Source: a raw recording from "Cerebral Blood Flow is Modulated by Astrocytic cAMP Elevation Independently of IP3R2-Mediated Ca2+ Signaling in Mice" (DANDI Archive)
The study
Astrocytes wrap the brain's blood vessels. The authors ask whether raising astrocyte cAMP changes vessel diameter, and whether this needs calcium release through IP3R2. bPAC, a bacterial enzyme that makes cAMP under blue light, was expressed in mouse cortical astrocytes by AAV.

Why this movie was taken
It is one of a set of one-photon recordings of astrocyte calcium in bPAC and control mice given blue light; nobody chose it for what it shows. Awake female C57BL/6j mouse, about 10 weeks, somatosensory cortex from above. Left: red astrocytic calcium indicator (brighter when calcium rises); vessels are dark, single cells not resolved. Right: smoothed change from the first 14 s (mid-grey none, white brighter, black dimmer; linear, -74.1% to +74.1%). A blue-light pulse is expected at about 14 s, but it is not stored or clearly visible in this file; the time comes from other recordings. Clip 0 to 89.4 s, 150 frames about 0.6 s apart, each averaging 3 raw frames (5 Hz); excerpt of raw frames 255-704 of 1600. Blood volume, movement and bleaching also change brightness; motion and bleaching are uncorrected. No spatial scale; the picture may be rotated or mirrored.

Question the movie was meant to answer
Does the astrocyte calcium signal change around and after the expected light pulse, and if so when, where and in which direction?

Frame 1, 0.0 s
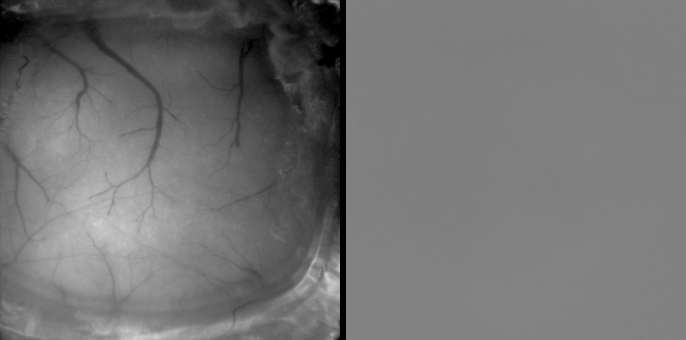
The cortical astrocytes here form a continuous sheet around the vessels, wrapping them with endfeet, and in this awake mouse they appear to be at their baseline calcium level. The change map is almost uniformly neutral, so no region stands out from its average over the first 14 s. Resting calcium need not be zero, and the brighter tissue between the vessels may simply have more indicator, more light or less overlying blood. The pial vessels, thick trunks tapering into fine branches plus paler, thinner vessels crossing between them, are dark because blood lacks the indicator and absorbs light.

In other work, astrocyte calcium rises mainly when Gq-coupled receptors generate IP3, which opens IP3R2 on the endoplasmic reticulum. In awake mice, noradrenaline released during arousal can do this across wide areas of cortex within seconds. cAMP is a separate messenger, acting through PKA and Epac, and may influence calcium release or vessel tone.

If this animal expresses bPAC, blue light would make cAMP inside its astrocytes directly, bypassing receptors. The test is whether calcium then follows, rising or falling, and whether the change is widespread or local. Blood volume shifts could mimic either direction, so vessel shadows need watching alongside the tissue.

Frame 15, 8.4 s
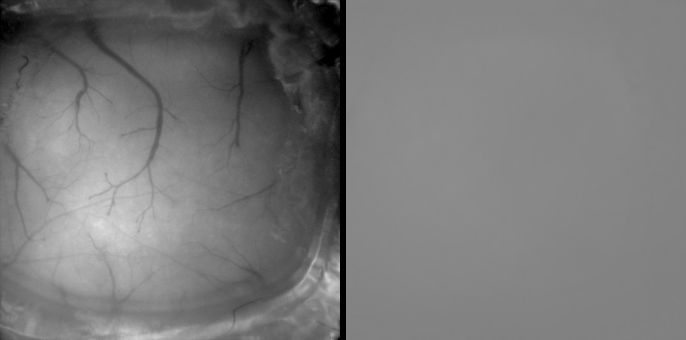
The cortical astrocytes drift around baseline: the sheet dims by about 5% at 3 to 5 s, is back near neutral by 7 s, and is about 4 to 7% brighter across the cortex at 8.4 s. This comes before the expected pulse, so if that timing holds, bPAC-made cAMP is not the cause.

The late rise could be the start of a spontaneous, arousal-linked calcium increase, since noradrenaline reaches many astrocytes at once and no focus stands out. The margins beyond the cortex gain less, only about 0.5 to 3%, so a simple change in excitation light explains it poorly. Extra or lost blood could still contribute to both the dip and the rise.

At 7.2 s, just before the rise, a faint pale trace runs along the large pial trunk and the margins brighten briefly. Both are gone by the next moment, which fits a brief body or brain movement better than a change in vessel tone, and the trunk shows no visible lasting change in calibre.

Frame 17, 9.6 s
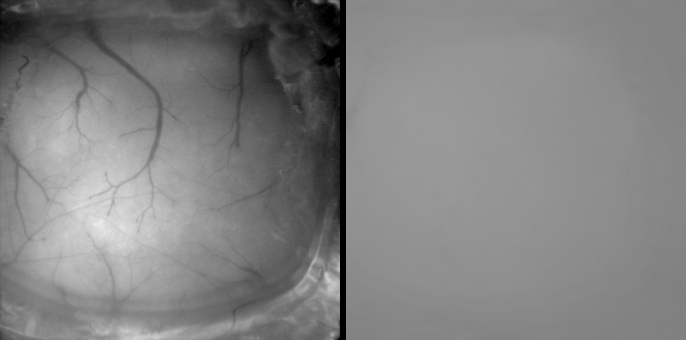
The astrocytes now appear to be raising calcium together across the exposed cortex. The sheet climbs steadily through 9.0 s to roughly a tenth above its early average at 9.6 s, about 9% over the tissue across the large pial trunk and 14% around the neighbouring pial vessel. Because that average includes this period, the true rise may be larger. The lift follows the outline of the cortex, while the margins rise less; scattered tissue fluorescence could explain that weaker lift outside.

No focus or travelling front is visible, so a shared input fits better than spread from cell to cell. Probably this is an arousal or movement response, with noradrenaline driving Gq and IP3-dependent release in many astrocytes at once; the brief trace and margin flicker at 7.2 s would suit a movement just before it, but behaviour is not recorded here. Shared swings of about this size also occur in two control mice of this study, so they do not need bPAC. The pial trunks and branches keep their visible calibre, though loss of blood from unresolved capillaries could add to the brightening.

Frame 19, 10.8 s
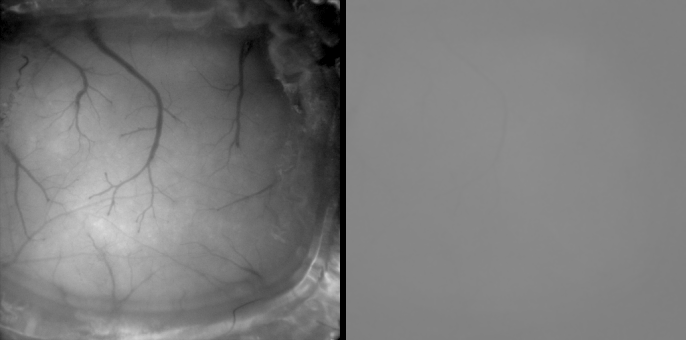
The astrocyte sheet is losing most of its brief rise. Its signal falls through 10.2 s, and by 10.8 s it is only about 5% above its early average. The fall is shared across the cortex, with no retreating front, so the input or optical cause behind the rise was probably shared too.

At the same time, a thin darker trace appears along the large pial trunk, faint at 10.2 s and clearer at 10.8 s. It is a single line with no bright partner along the other edge, and the brain has not moved sideways by any measurable amount, so slight extra blood in the trunk fits better than a shift. The raw calibre is not visibly different, so any dilation is small.

Incoming blood would absorb light and could speed this fall. In other work, cortical arteries are dilated 3 to 4 s after running starts (PMC7556878), which would suit a movement near 7 s. The calcium reading of the 9.6 s rise is therefore less secure. All of this still precedes the expected light pulse, and so shows how much the baseline fluctuates.

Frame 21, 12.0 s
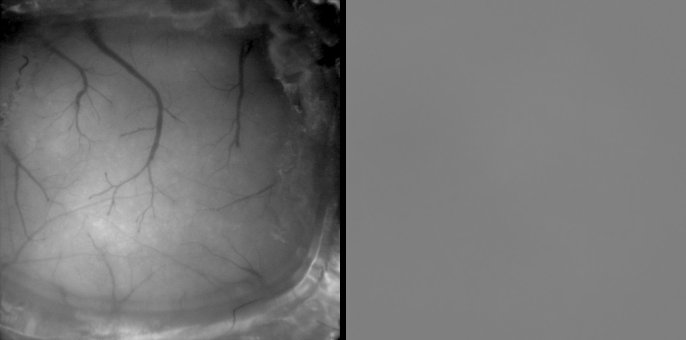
The astrocyte sheet is back at about its early average: the rise is within 1 to 3% of it by 11.4 s and the cortex stays near neutral at 12.0 s. The tissue around the neighbouring pial vessel may sit a percent or so below the rest, too little to call a local calcium fall.

The darker trace along the large pial trunk fades over the same interval, and its calibre looks unchanged. If it was a slight, brief filling of the vessel with blood, that has ended; a small focus change is still possible, but no sideways brain shift accompanies it.

The whole episode lasted only about 4 s, from 8 s to 12 s. A short, shared calcium event driven by arousal is still possible, but blood volume or movement probably contributed. With the expected pulse about 2 s away, the astrocytes enter it near baseline, and a light response should outlast or exceed this spontaneous swing of about a tenth to be convincing.

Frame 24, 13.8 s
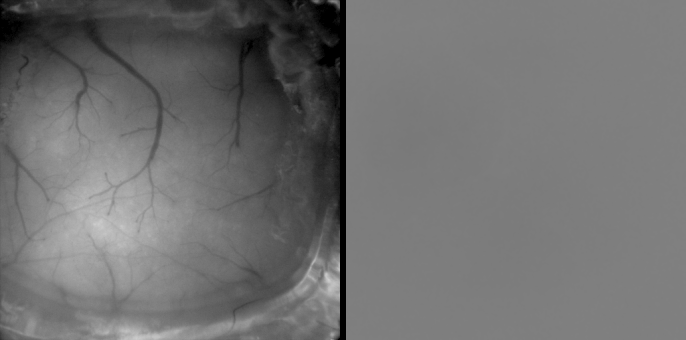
The astrocytes stay at rest up to the expected pulse. From 12.0 to 13.8 s the sheet settles one to three percent below its early average, most around the pial vessel neighbouring the large trunk, which is no more than baseline wander. No patch or front emerges, and the trunks and fine branches keep their position and visible calibre, so neither a local calcium event nor a vessel response is under way.

The earlier swing therefore left at most this trivial dip, and because that swing itself raised the early average, part of the dip is a matter of reference. Whatever drove it, calcium, blood volume or movement, had ended. If the timing holds, bPAC has not yet been activated and cAMP should be at its resting level. In other work, cAMP made by bPAC opens a cAMP-gated channel within about 1.2 s of the start of light (PMC8522238), so a calcium response could begin within a second or so, whereas a jump that appears at once and everywhere would more likely be optical.

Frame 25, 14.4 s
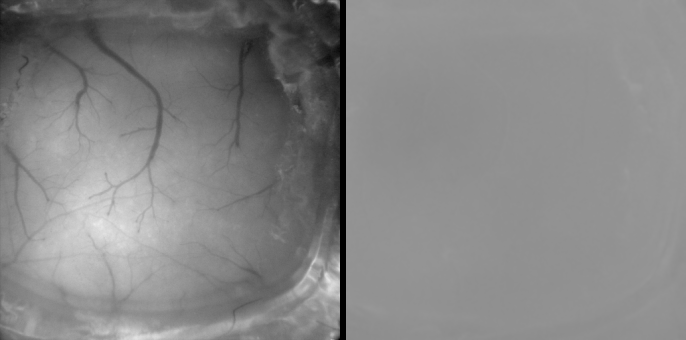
The whole sheet brightens abruptly at the expected pulse, but this is mostly the blue light itself rather than an astrocyte calcium response. Within one 0.6 s step the signal rises by roughly a tenth almost everywhere, somewhat less around the pial vessel neighbouring the large trunk. The margins beyond the cortex rise just as much, about 9 to 12%, unlike at 9.6 s, when the lift followed the cortical outline.

In two control mice of the same study, a recorded 1 s blue pulse gives an even flash of similar size at this same moment, from light leaking into the camera. Astrocytes would first have to accumulate cAMP and then engage PKA or Epac, so the near-uniform jump is best read as that leak. A small calcium rise beneath it cannot be excluded.

The pial trunks and branches keep their calibre, so no vessel response shows. The flash puts the pulse close to 14.2 s. The optical part should drop when the light ends, while calcium driven by cAMP could outlast it.

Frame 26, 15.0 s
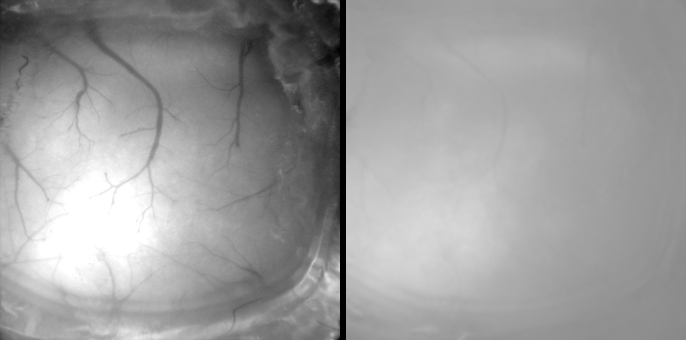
The astrocyte sheet now brightens much more strongly and unevenly, so a real calcium rise emerges beneath the light flash. Since 14.4 s the signal has climbed from about a tenth to roughly 45% above baseline in the tissue around the lower branches of the large pial trunk. It reaches nearly 30% in a band near the opposite cortical edge and around the neighbouring pial vessel, and about 20% across the trunk.

Stray light cannot explain this. The far margins beyond the cortex are already falling, from about 10 to 12% to 7 to 10%, while the tissue climbs, and in two control mice the flash also declines at this moment. The trunk rises less than its surroundings, which points to fluorescence from the tissue itself. The leak probably adds less than a tenth.

An onset within a second of light is quick but possible: bPAC raises cAMP within about 1 s in other cells (PMC8522238), and cultured astrocytes given a light-driven Gs receptor raise calcium through adenylate cyclase, phospholipase C and released ATP (PMC4169180). Unevenly lit, photoactivated indicator remains an alternative. The trunk's calibre looks unchanged.

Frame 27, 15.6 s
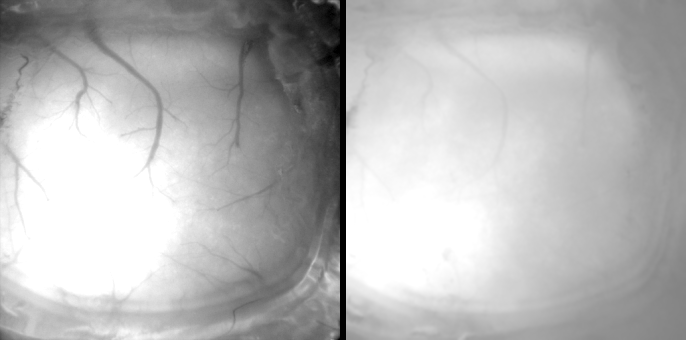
The astrocyte sheet is still brightening steeply although the blue light has probably ended, which makes a large calcium rise the best reading. In 0.6 s the signal climbs to nearly 40% above baseline even in the weaker tissue across the large pial trunk. It reaches about 60% around the neighbouring pial vessel, about 50% in the band near the opposite cortical edge, and the top of the scale, at least about 74%, around the trunk's lower branches. The margins beside the bright cortex gain about 30%, probably scattered fluorescence, while the far margins fall back to about 4 to 7%.

That fall marks the end of the leak, so the tissue rise now continues without it. In two control mice with a red astrocyte indicator the signal is back near baseline by this moment, so neither stray light nor photoactivation of the indicator produces such a rise there.

The tissue around the lower branches leads by a fraction of a second and goes furthest, but no front crosses the cortex. Stronger light or more bPAC there would do this. The trunk rises less than its surroundings and keeps its calibre; its finer branches are lost in the glare.

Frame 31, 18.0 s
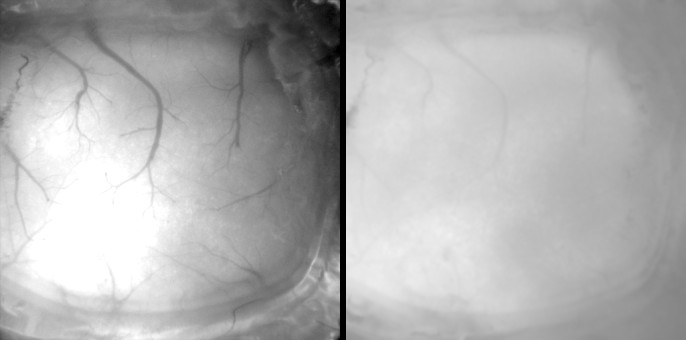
The astrocyte signal peaks at about 16.2 s, some 2 s after the light starts, and then falls smoothly across the cortex. Around the lower branches of the large pial trunk it drops from beyond the top of the scale (at least 74%) to about 55% above baseline by 18.0 s; tissue across the trunk settles lower, from about 45% to between 30 and 35%. The same regions stay strongest, and the shrinking blown-out area is tissue dropping back below the display limit, not a retreating wave.

This rise far exceeds the earlier swing of about a tenth. It continued for about a second after the leak had ended in the far margins, and its rounded peak and gradual decline fit calcium release followed by clearance, probably by SERCA and membrane pumps. Photoactivated indicator should instead start to relax when the light stops, and control mice show no such rise. Incoming blood could steepen the fall. The reappearing branches show no clear diameter change.

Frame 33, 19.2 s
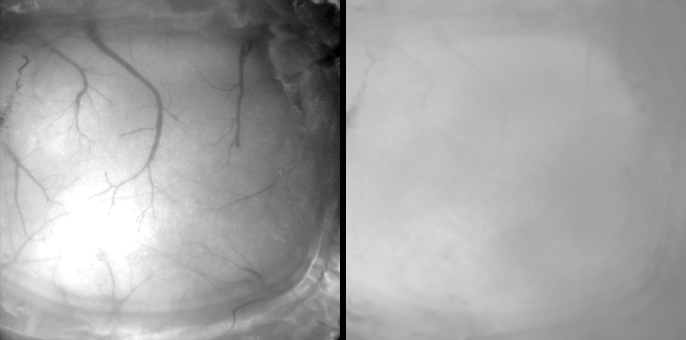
The astrocyte signal keeps falling across the whole cortex, with no sign of a second release. Between 18.0 and 19.2 s, the tissue around the lower branches of the large pial trunk declines from about 55% to just over 40% above baseline, and the weaker tissue across the trunk from about 33% to about 24%. Both lose roughly a quarter of their signal, so the regional pattern persists with no retreating front.

A shared fractional loss is what calcium clearance at one common rate would give. Clearance into the endoplasmic reticulum and out of the cells now probably outpaces release, even if cAMP is still raised. More blood absorbing light could add to the shared decline.

The trunk's dark trace in the change map fades as the surrounding tissue dims. It was therefore probably mainly the vessel gaining less fluorescence than its neighbours, which weakens the earlier possibility of dilation. The trunk and the fine branches re-emerging from the glare show no clear calibre change.

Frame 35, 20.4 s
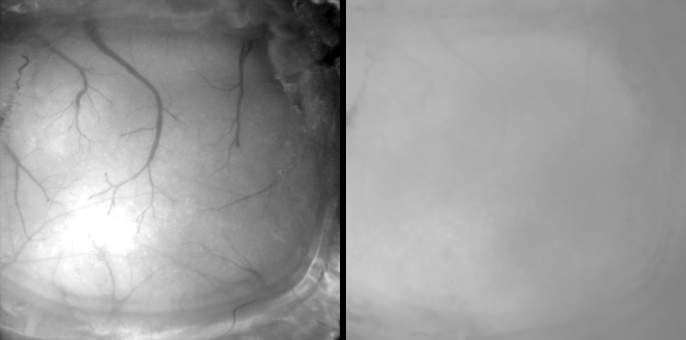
The astrocyte signal is still subsiding across the cortex, but more slowly, as expected when calcium clearance approaches rest. From 19.2 to 20.4 s, the tissue around the lower branches of the large pial trunk eases to about 35% above baseline, and the weaker tissue across the trunk to about 18%. The fall is smooth and shared, with no new focus or second rise.

About 6 s after the light, even the weakest cortex remains above the earlier spontaneous swing. In other work, the photoactivated red indicator R-GECO1 relaxes with a half-time of about 0.6 to 0.9 s and RCaMP shows no such effect (PMC3586699). Control mice here lose the flash within about a second. This lingering elevation therefore favours calcium, perhaps with raised cAMP sustaining some release: bPAC's activity decays with a time constant of about 10 s in other work (PMC8522238).

The pale vessel crossing the brightest tissue re-emerges as the glare shrinks. It and the darker branches show no clear calibre change, although unresolved capillary blood could still steepen the decline.

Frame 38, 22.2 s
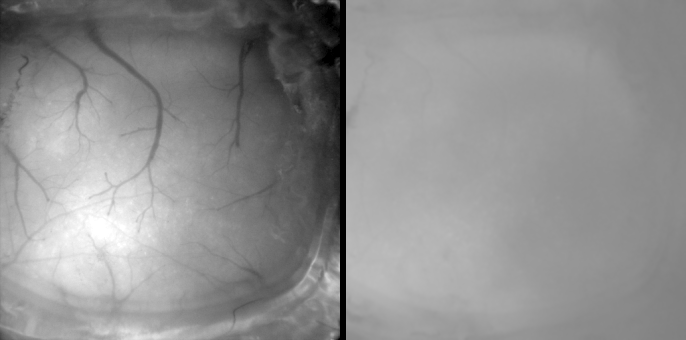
The astrocyte signal keeps subsiding towards rest, and the decline is slowing. From 20.4 to 22.2 s, the tissue around the lower branches of the large pial trunk falls from about 35% to about 26% above baseline. The weakest cortex across the trunk falls from about 18% to 11 or 12%, now about the size of the earlier spontaneous swing. No new focus or second rise appears.

The weaker tissue has lost a larger fraction of its remaining signal, about a third against a quarter. Uniform clearance at one rate should keep the regions in proportion, so release may be more sustained in the strongly responding astrocytes, as would be expected where more cAMP was made. Alternatively, extra capillary blood or bleaching could be subtracting a similar amount everywhere.

As the glare shrinks, more of the pale vessels crossing the brightest tissue reappear. These vessels and the trunk show no clear calibre change.

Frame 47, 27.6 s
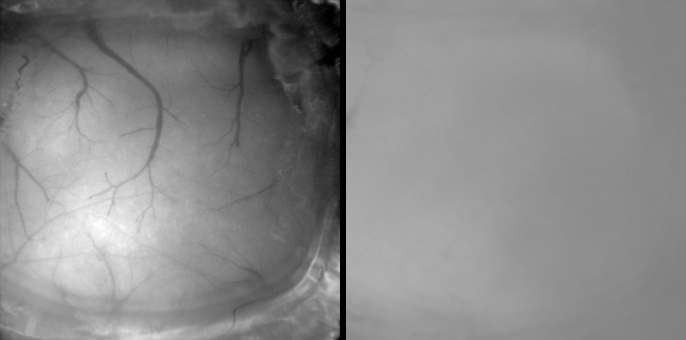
The astrocyte signal has moved from a quick fall into a slow, raised tail, so return to rest is incomplete about 13 s after the light. It almost levels off from about 23 to 26 s; between 22.2 and 27.6 s, the tissue around the lower branches of the large pial trunk eases only from about 26% to about 20% above baseline, and the weaker cortex across the trunk from about 12% to 9%. No new focus or clear renewed rise appears.

Two processes now seem likely: a fast one, with a time constant of about 2 s, that has mostly ended, and a slow one that persists. Clearance may be nearly balanced by low-level release, which lingering cAMP signalling could support. In other work bPAC's activity decays with a time constant of about 10 s, and PKA activity raised by a related light-driven cyclase takes about 10 min to return (PMC8522238). Two control mice show no such tail: their signal returns to near baseline as soon as the flash ends, then wanders freely.

The trunk and the pale crossing vessels keep their calibre, so the tail has no visible vascular counterpart.

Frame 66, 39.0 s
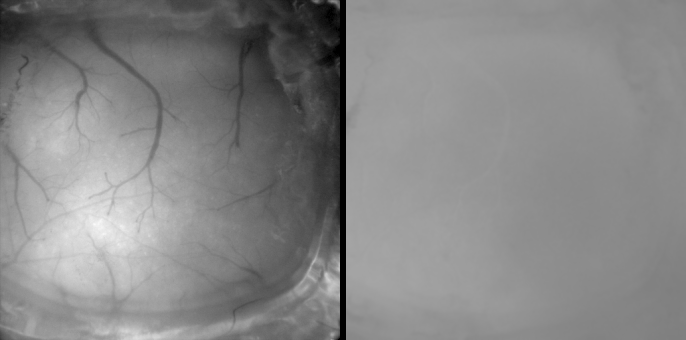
The astrocyte sheet stays in its slow, raised tail, and the strongly responding regions are gradually relaxing toward the rest. From 27.6 to 37.2 s, the tissue around the lower branches of the large pial trunk slips from about 20% to 15% above baseline, and the weakest cortex across the trunk from about 9% to 5 to 7%. No local focus or wave appears. If this is calcium, release and clearance are now almost balanced, possibly with lingering cAMP signalling. Slow drift in light or blood volume could also move a level this low, so duration alone does not prove a cAMP effect.

From about 38 s, a faint pale trace appears along the large trunk, as it did briefly at 7.2 s. Slight constriction could expose more fluorescent tissue at the vessel edge, but at 39.0 s new texture also appears in the non-cortical margin, which favours a small movement or focus change. The trunk's visible calibre is unchanged.

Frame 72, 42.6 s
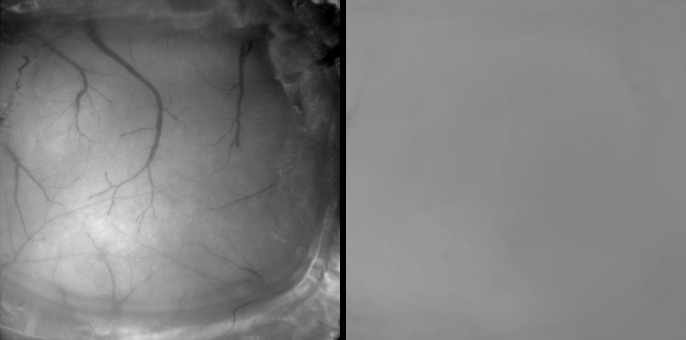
The astrocyte sheet slips closer to rest, but through a small shared bump and drop rather than along its slow tail. The signal rises by 2 or 3% to a brief maximum near 40.2 s, then loses 5 to 10% across the cortex by 42.6 s. This leaves the tissue around the lower branches of the large pial trunk about 10% above baseline and the weakest cortex across the trunk about 3 to 4% above it.

Calcium clearance alone should not speed up so late and so widely. A brief shared lift that has now ended, or more blood absorbing light, probably rides on the tail; the size is within the spontaneous swings seen before the pulse. A fall in residual calcium release is also possible.

The pale trace along the trunk strengthens to about 40 s and then fades by more than half with the drop. That fits a small focus change reversing, or a slight narrowing relaxing as blood returns, but the trunk's visible calibre does not change.

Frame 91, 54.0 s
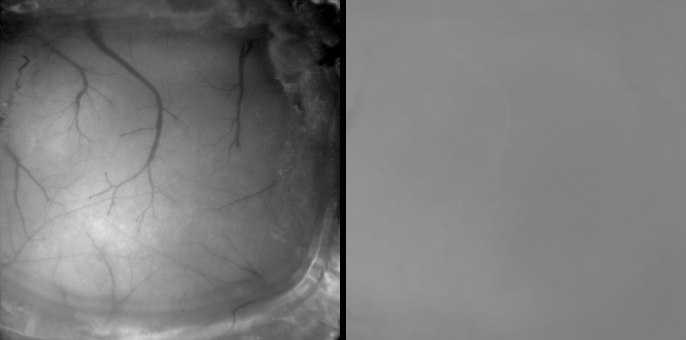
The astrocyte sheet comes close to its pre-pulse level. Small shared lifts at about 44 s and 49 s do not last, and by 54.0 s the tissue around the lower branches of the large pial trunk is about 7% above baseline, while the weakest cortex across the trunk is within a percent or two of it. If the tail is residual calcium, clearance has nearly caught up with release, as expected if bPAC-made cAMP is fading. Bleaching could pull the signal down and hide a small remaining elevation, and swings this small also occur before the pulse.

The pale trace along the trunk returns by 44.4 s and stays, with fluctuations, to 54.0 s, so a brief disturbance that had reversed now looks too simple. It remains while the margin texture that suggested movement weakens, but the brain has not moved sideways by any measurable amount. Slight narrowing is possible, as is a slow focus change or bleaching of the surrounding tissue, and the trunk's calibre is unchanged.

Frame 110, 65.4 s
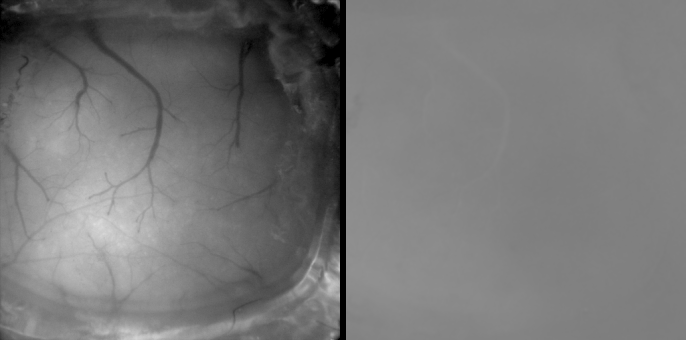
The astrocyte sheet is now almost back to its pre-pulse level. From 54.0 to 65.4 s, the tissue around the lower branches of the large pial trunk eases from about 7% to 4% above baseline, while the weakest cortex across the trunk stays near zero, with no new focus or second rise. If this is calcium, release and clearance have nearly rebalanced about 50 s after the light, so bPAC-made cAMP is no longer sustaining an obvious elevation. Uncorrected bleaching would pull in the same direction.

The pale trace along the trunk flickers, weakest near 60 s, but slowly strengthens overall, with a fainter one along the neighbouring pial vessel. The trunk's shadow is becoming shallower without becoming narrower, and no dark edge betrays a sideways shift. Narrowing alone should also reduce the width, so a focus change, or bleaching of tissue around the vessels, explains the trace at least as well.

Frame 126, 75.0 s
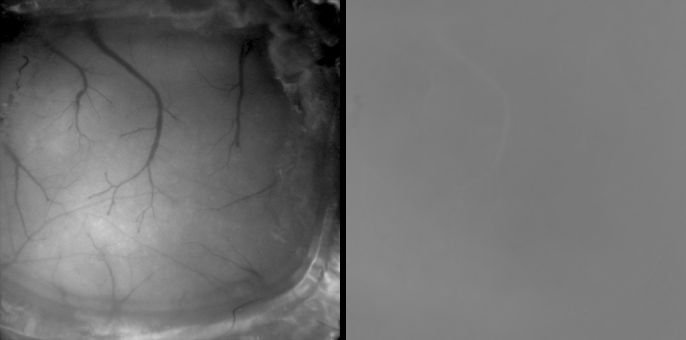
The astrocyte sheet completes its return to the pre-pulse level and may dip slightly below it. By 75.0 s the tissue around the lower branches of the large pial trunk is within about a percent of its early average, and the cortex across the trunk is about 3 to 4% below. If the long tail was residual calcium, clearance has caught up with release about a minute after the light. The last small loss is shared across the sheet and no larger than the earlier swings, so bleaching or extra blood could account for it; control mice also drift below their starting level. It is not evidence that cAMP pushes calcium below rest.

The pale trace along the trunk persists throughout, sometimes reaching its lower branches, while the surrounding tissue darkens. Similar pale traces along vessels appear in a control mouse, so they do not need bPAC. The trunk's shadow is shallower but no narrower, which suits stronger bleaching of tissue than of the light scattered over vessels, or a lasting focus change, better than narrowing.

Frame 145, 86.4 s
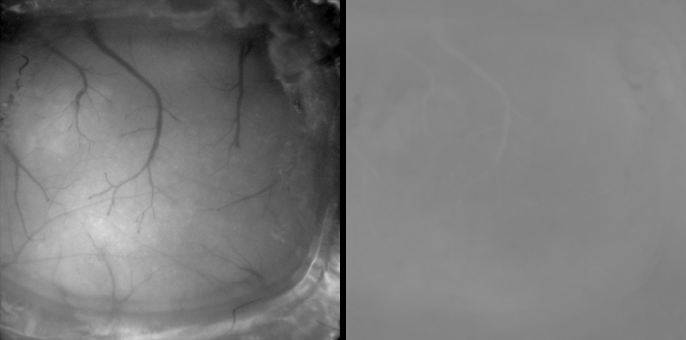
The astrocyte sheet brightens again after a quiet spell, probably in a spontaneous, shared swing rather than a renewed bPAC response. It sinks to about 4 to 6% below its early average near 81 s, is still 2 to 4% below at 82.8 s, then rises by about 6 to 8% across the cortex by 86.4 s, to 3 or 4% above. That is smaller than the swing before the pulse, and the rise is similar everywhere, so it does not favour the region that responded most strongly to the light.

New texture in the non-cortical margin from 84.0 s to 86.4 s suggests movement. Arousal with movement could release noradrenaline and raise calcium in many astrocytes at once, but the far margins near the moving texture brighten too, so motion, focus or light could account for part of it.

The pale traces along the trunk and the neighbouring pial vessel sharpen with the lift. Slight narrowing, with less blood absorbing light, would fit both changes, but so would a focus change, and neither vessel is visibly narrower. The sharpening during a rise makes bleaching alone a poorer explanation for the traces.

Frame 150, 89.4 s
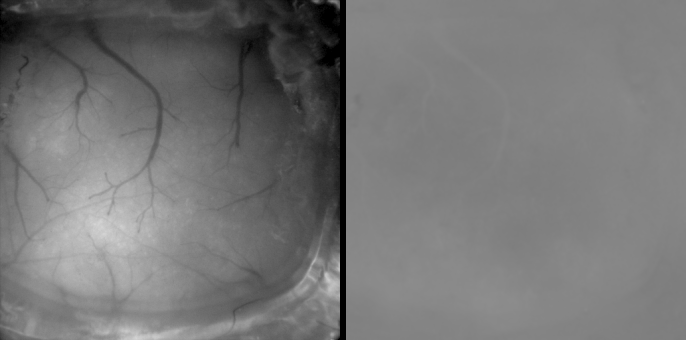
The astrocyte sheet settles back toward its early average, so the late lift was a brief shared swing lasting a few seconds, not a second release. The signal climbs slightly further to about 5 or 6% at 87.0 s, then eases by 88.2 s, leaving most cortex within a few percent of its pre-pulse level by 89.4 s, with no focus or front.

The pale trace along the large pial trunk nearly vanishes at 88.2 s, as the margin texture weakens, then returns faintly. Because trace and margin change together, movement or focus now explains the sharpening at 86.4 s better than narrowing; the trunk's calibre is unchanged.

Over the whole clip, the one response well beyond baseline swings is the rise at the light pulse, peaking near 16.2 s around the trunk's lower branches and decaying over about a minute. An even flash of leaking light came first, but the rise outlasted it. Two control mice given blue light show the flash and no such rise, whereas four recordings of bPAC mice, this one included, all show it. Astrocyte calcium driven by bPAC is therefore the likeliest cause; this recording alone cannot show the route from cAMP to calcium.

